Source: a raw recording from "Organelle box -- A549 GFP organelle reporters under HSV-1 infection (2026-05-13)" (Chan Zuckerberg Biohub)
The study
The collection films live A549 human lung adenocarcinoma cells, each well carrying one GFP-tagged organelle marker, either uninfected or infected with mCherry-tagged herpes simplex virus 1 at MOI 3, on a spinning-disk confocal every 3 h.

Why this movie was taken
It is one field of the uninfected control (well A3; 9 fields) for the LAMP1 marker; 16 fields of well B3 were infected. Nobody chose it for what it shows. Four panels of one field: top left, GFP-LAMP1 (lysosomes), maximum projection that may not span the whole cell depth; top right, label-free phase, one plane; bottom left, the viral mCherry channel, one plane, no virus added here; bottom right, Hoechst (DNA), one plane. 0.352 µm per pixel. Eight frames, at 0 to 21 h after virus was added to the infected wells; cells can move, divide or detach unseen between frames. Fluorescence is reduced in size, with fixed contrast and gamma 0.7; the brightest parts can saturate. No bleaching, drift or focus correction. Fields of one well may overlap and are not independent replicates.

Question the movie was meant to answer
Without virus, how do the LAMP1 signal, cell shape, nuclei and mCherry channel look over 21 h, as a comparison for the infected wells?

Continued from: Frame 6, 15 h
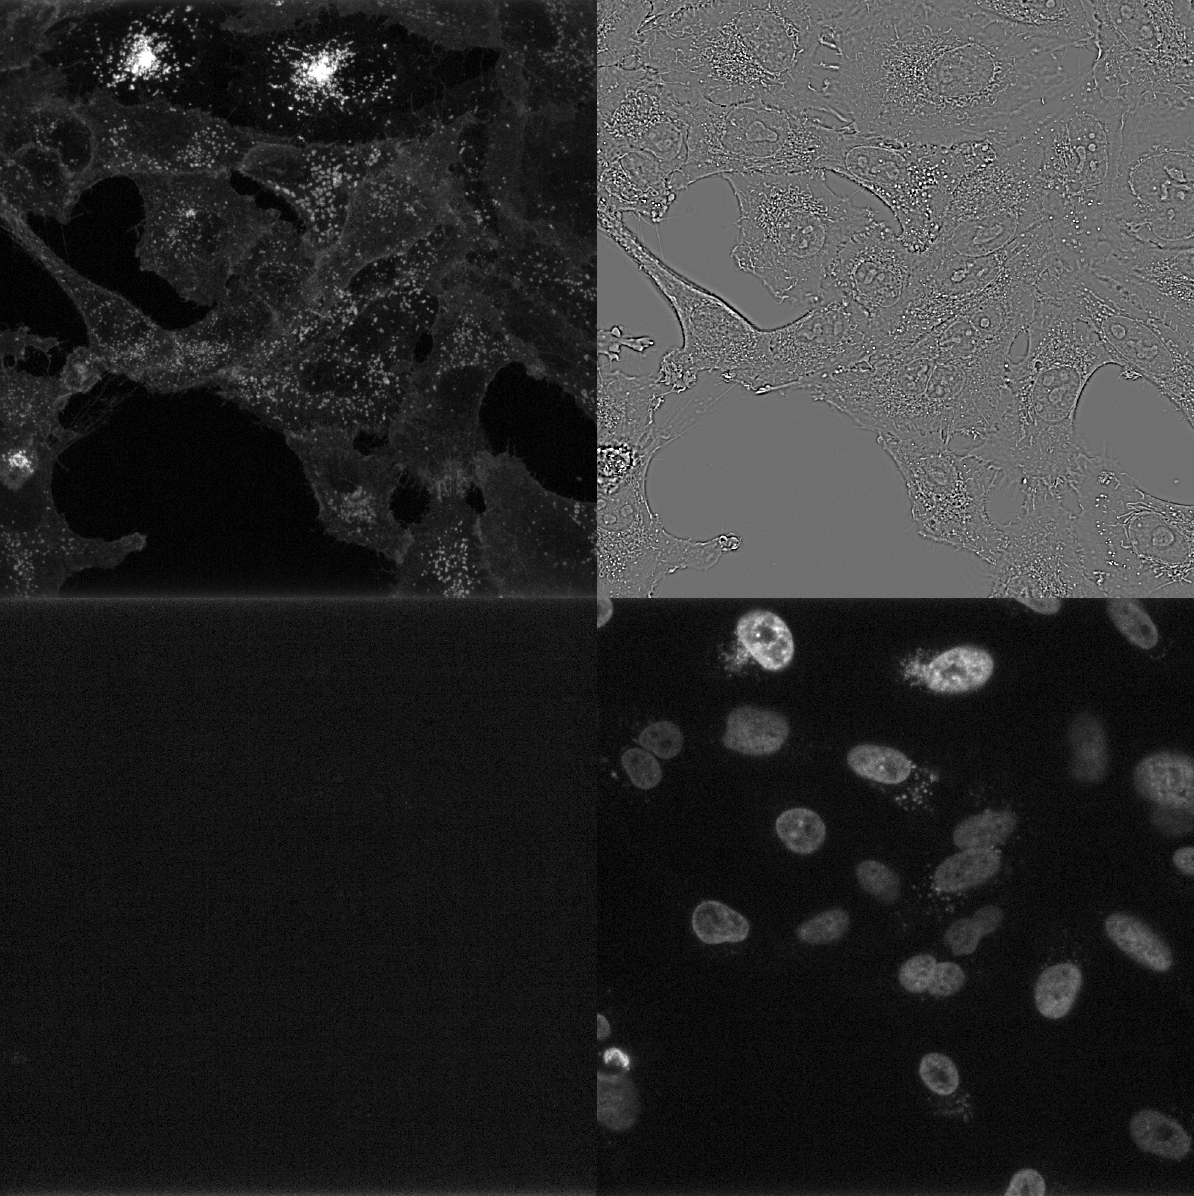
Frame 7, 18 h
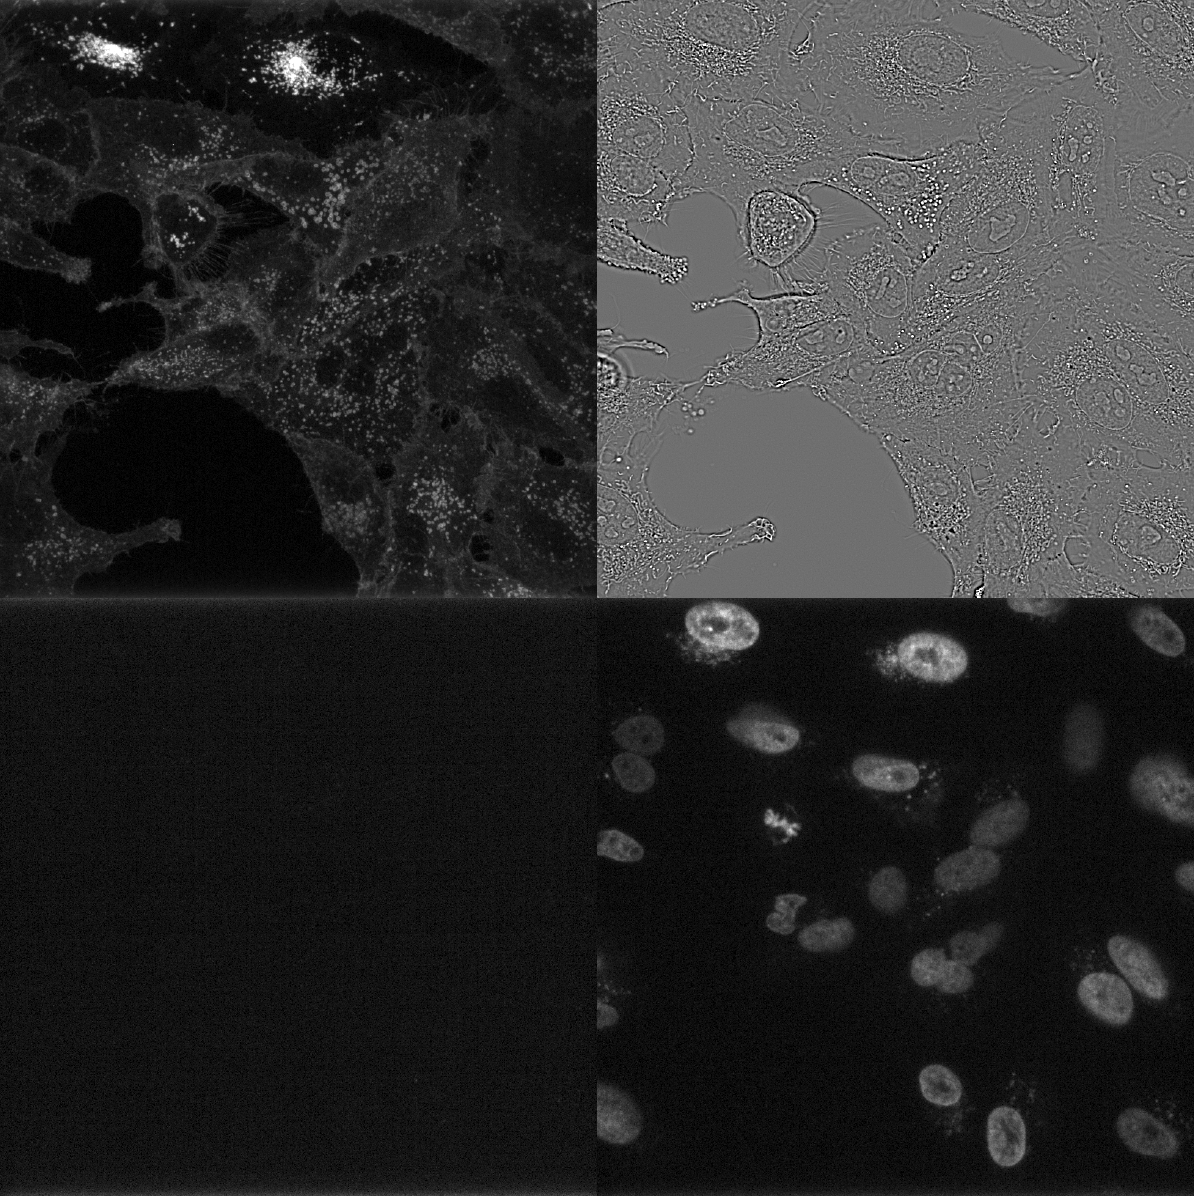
A cell at the gap margin has entered mitosis without virus, giving the first clear mitotic figure. It was spread around a round interphase nucleus at 15 h; now it has rounded up, and retraction fibres still tether it to the substrate. Its chromosomes form a ragged bar about 16 by 8 µm with some chromatin lying off it, fitting late prometaphase or metaphase with incomplete alignment. Its LAMP1 puncta have drawn into two main clusters about 12 µm apart, one on each broad face of the bar, where the spindle poles should lie. Spindle microtubules probably collect or corral them, which would help share lysosomes between daughters, but no spindle marker shows this. In other cells, mitotic lysosomes mostly disperse, with some docking near the chromosomes, and whether motors place them is unsettled [PMC8414588].

The long process across the gap is gone. Its cell probably recoiled into the sheet, where a sharply lobed, folded nucleus now lies, while a blunt-ended cell enters from the left; alternatively, the original cell withdrew leftward. The right-hand gap has closed as neighbouring cells spread and brought their nuclei together.

The dying cell's condensed chromatin and LAMP1 mass are no longer visible, though a rounded body nearby may be its remains. Without them, the faint mCherry patch is gone too, favouring autofluorescence.

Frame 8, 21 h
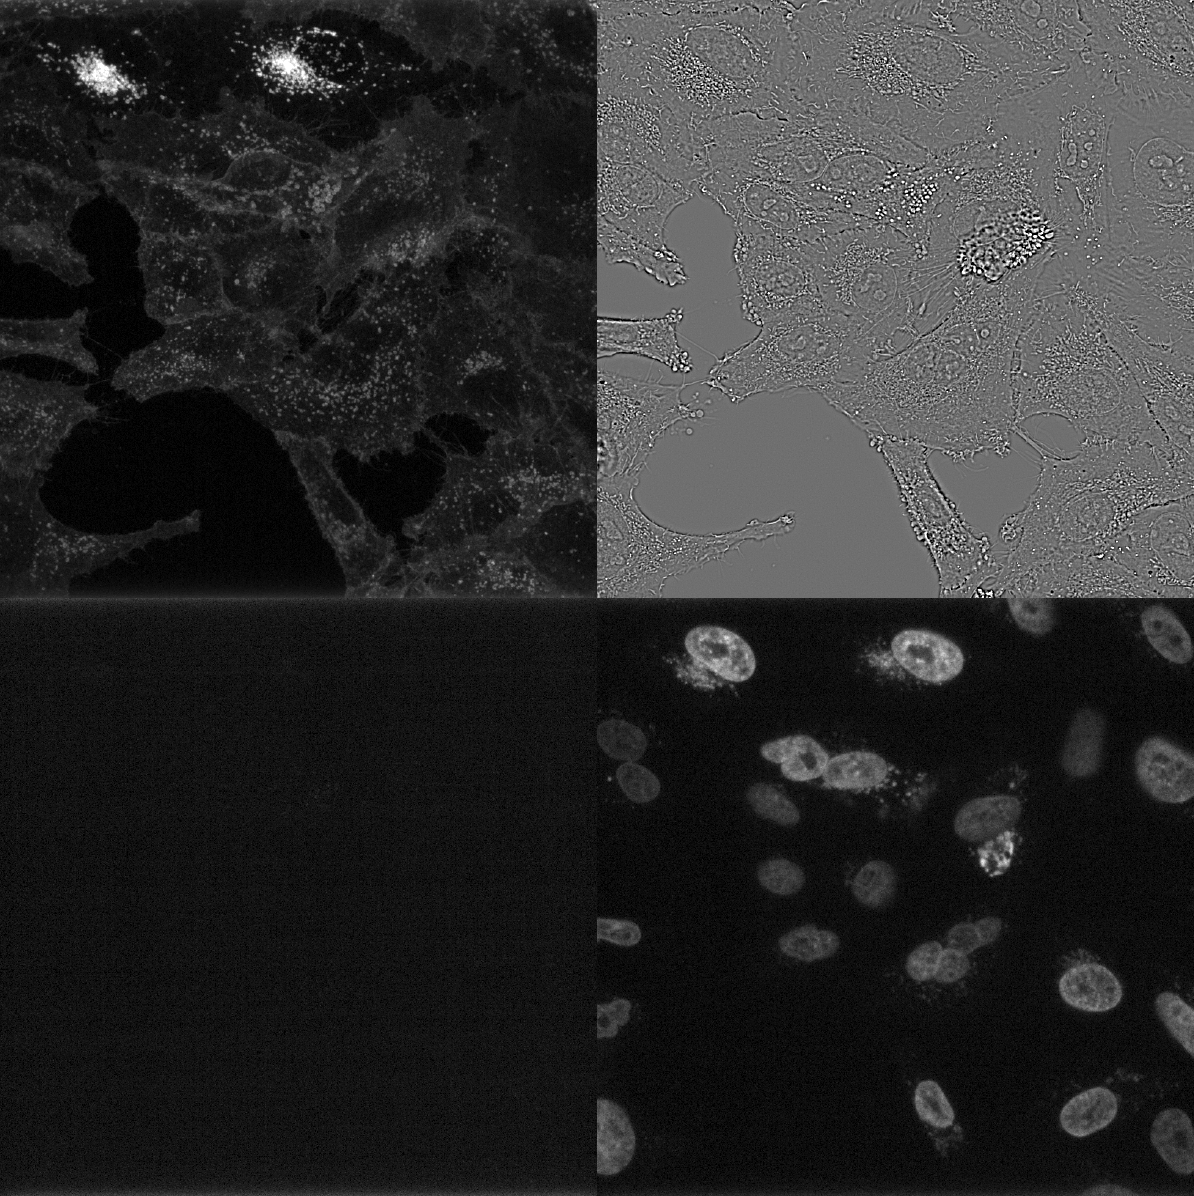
The mitotic cell has most likely divided and respread. Its condensed chromosomes are gone, and two similarly sized, dim nuclei lie one above the other in flat cells along the gap margin, each with a little under half the Hoechst signal of the single nucleus at 15 h. The lower one could instead be the formerly lobed nucleus, smoothed. LAMP1 is dispersed as small puncta there again, fitting lysosomes redistributing as interphase microtubules re-form.

In the sheet, where an oval nucleus of about 320 µm² lay, chromatin is now bright, clumped and shrunk to about a third of that area. It lies within or beneath a contracted, bubbly body roughly 30 by 20 µm, and fibres run from its margin as if a spread cell had pulled in. This probably marks apoptosis, with blebbing, although early mitosis or a dead cell lodged there is possible. LAMP1 there is a loose group of puncta, not a bright mass as in the earlier dying body.

Near the lower edge, two neighbours have pulled apart, opening a gap; one has narrowed into a contracted strap. The two brightest cells keep their juxtanuclear lysosomes. mCherry remains essentially dark, so division, a probable death and reshaping all belong to the uninfected baseline.

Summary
A549 cells balance actin-driven spreading against contraction and adhesion, while microtubule motors probably position their LAMP1-bearing lysosomes as they move. Throughout, the uninfected sheet spread, made and lost contacts, and opened and closed gaps. Its lysosomes followed changes in cell shape, stretching along the axis at 3 h and regathering beside the nucleus at 6 h in the two brightest cells, which kept juxtanuclear clusters through 21 h. Hoechst specks coincided with LAMP1 in every frame, so lysosomes probably trap the dye. At 15 h, a rounded body held condensed chromatin and a compact LAMP1 mass, fitting apoptosis, and two half-sized nuclei had replaced one, suggesting an unseen division. At 18 h, a cell at a gap margin rounded up in mitosis with its LAMP1 in two clusters on opposite faces of the chromosome bar; by 21 h it had most likely divided, respread and dispersed its lysosomes. Clumped chromatin at 21 h suggests a second death. Most other nuclei stayed in interphase, though several changed outline.

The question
The movie answers largely. Without virus, most cells keep scattered LAMP1 puncta and a faint surface signal, and a few hold dense perinuclear clusters (0 to 21 h). Typical LAMP1 puncta lose about half their brightness, steadily, while their number per cell area falls only about 17%. Three other uninfected fields of this well fade by 38 to 54%, so fading is part of the baseline; bleaching, flattening and focus prevent calling it lysosome loss. Cells stay attached but change shape continually. Nuclei are mostly oval, with lobed or paired ones from 0 h, one clear mitosis (18 h) and two probable deaths (15, 21 h). mCherry stays at background apart from faint, probably autofluorescent specks over lysosome-dense cells, clearest at 0 and 15 h; in one infected field the same channel fills cells from 9 to 12 h on. One field gives no event rates, and one infected field cannot establish a viral effect on lysosomes, especially as its puncta also dimmed, by about 36%.

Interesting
The two cells richest in lysosomal LAMP1 have little surface LAMP1 and the brightest Hoechst nuclei in all frames. They may sort LAMP1 differently, express a different construct level, contain more DNA, or export less dye, perhaps through lower ABCG2, which pumps Hoechst out of cells [PMC5381900]. The pattern is clear, the cause speculative. Surface LAMP1 staining, ABCG2 inhibition and fixed-cell DNA staining would test this.

Paired nuclei here are not all one thing. The left-hand pair belongs to two neighbouring cells, because a LAMP1-positive border runs between the nuclei, clear at 6 to 12 h and at 18 to 21 h. A touching pair near the centre stays together throughout without such a lasting border and may be binucleate or one lobed nucleus; lamin staining and z-stacks would decide. A border marker matters when scoring virus-induced fusion.

In the mitotic cell, LAMP1 sits on both presumed pole sides. Mitotic cells in two other uninfected fields show puncta more scattered around the chromosomes, so this may be one cell's state or a passing stage. Even sharing of lysosomes is plausible but untested; faster imaging with a tubulin marker would show whether the spindle gathers them.

The two probable deaths differ: LAMP1 is compacted at 15 h but not at 21 h. They may reflect different stages, death routes or initial LAMP1 levels. Confidence is low; frequent imaging with caspase and lysosomal-permeability reporters would test it.

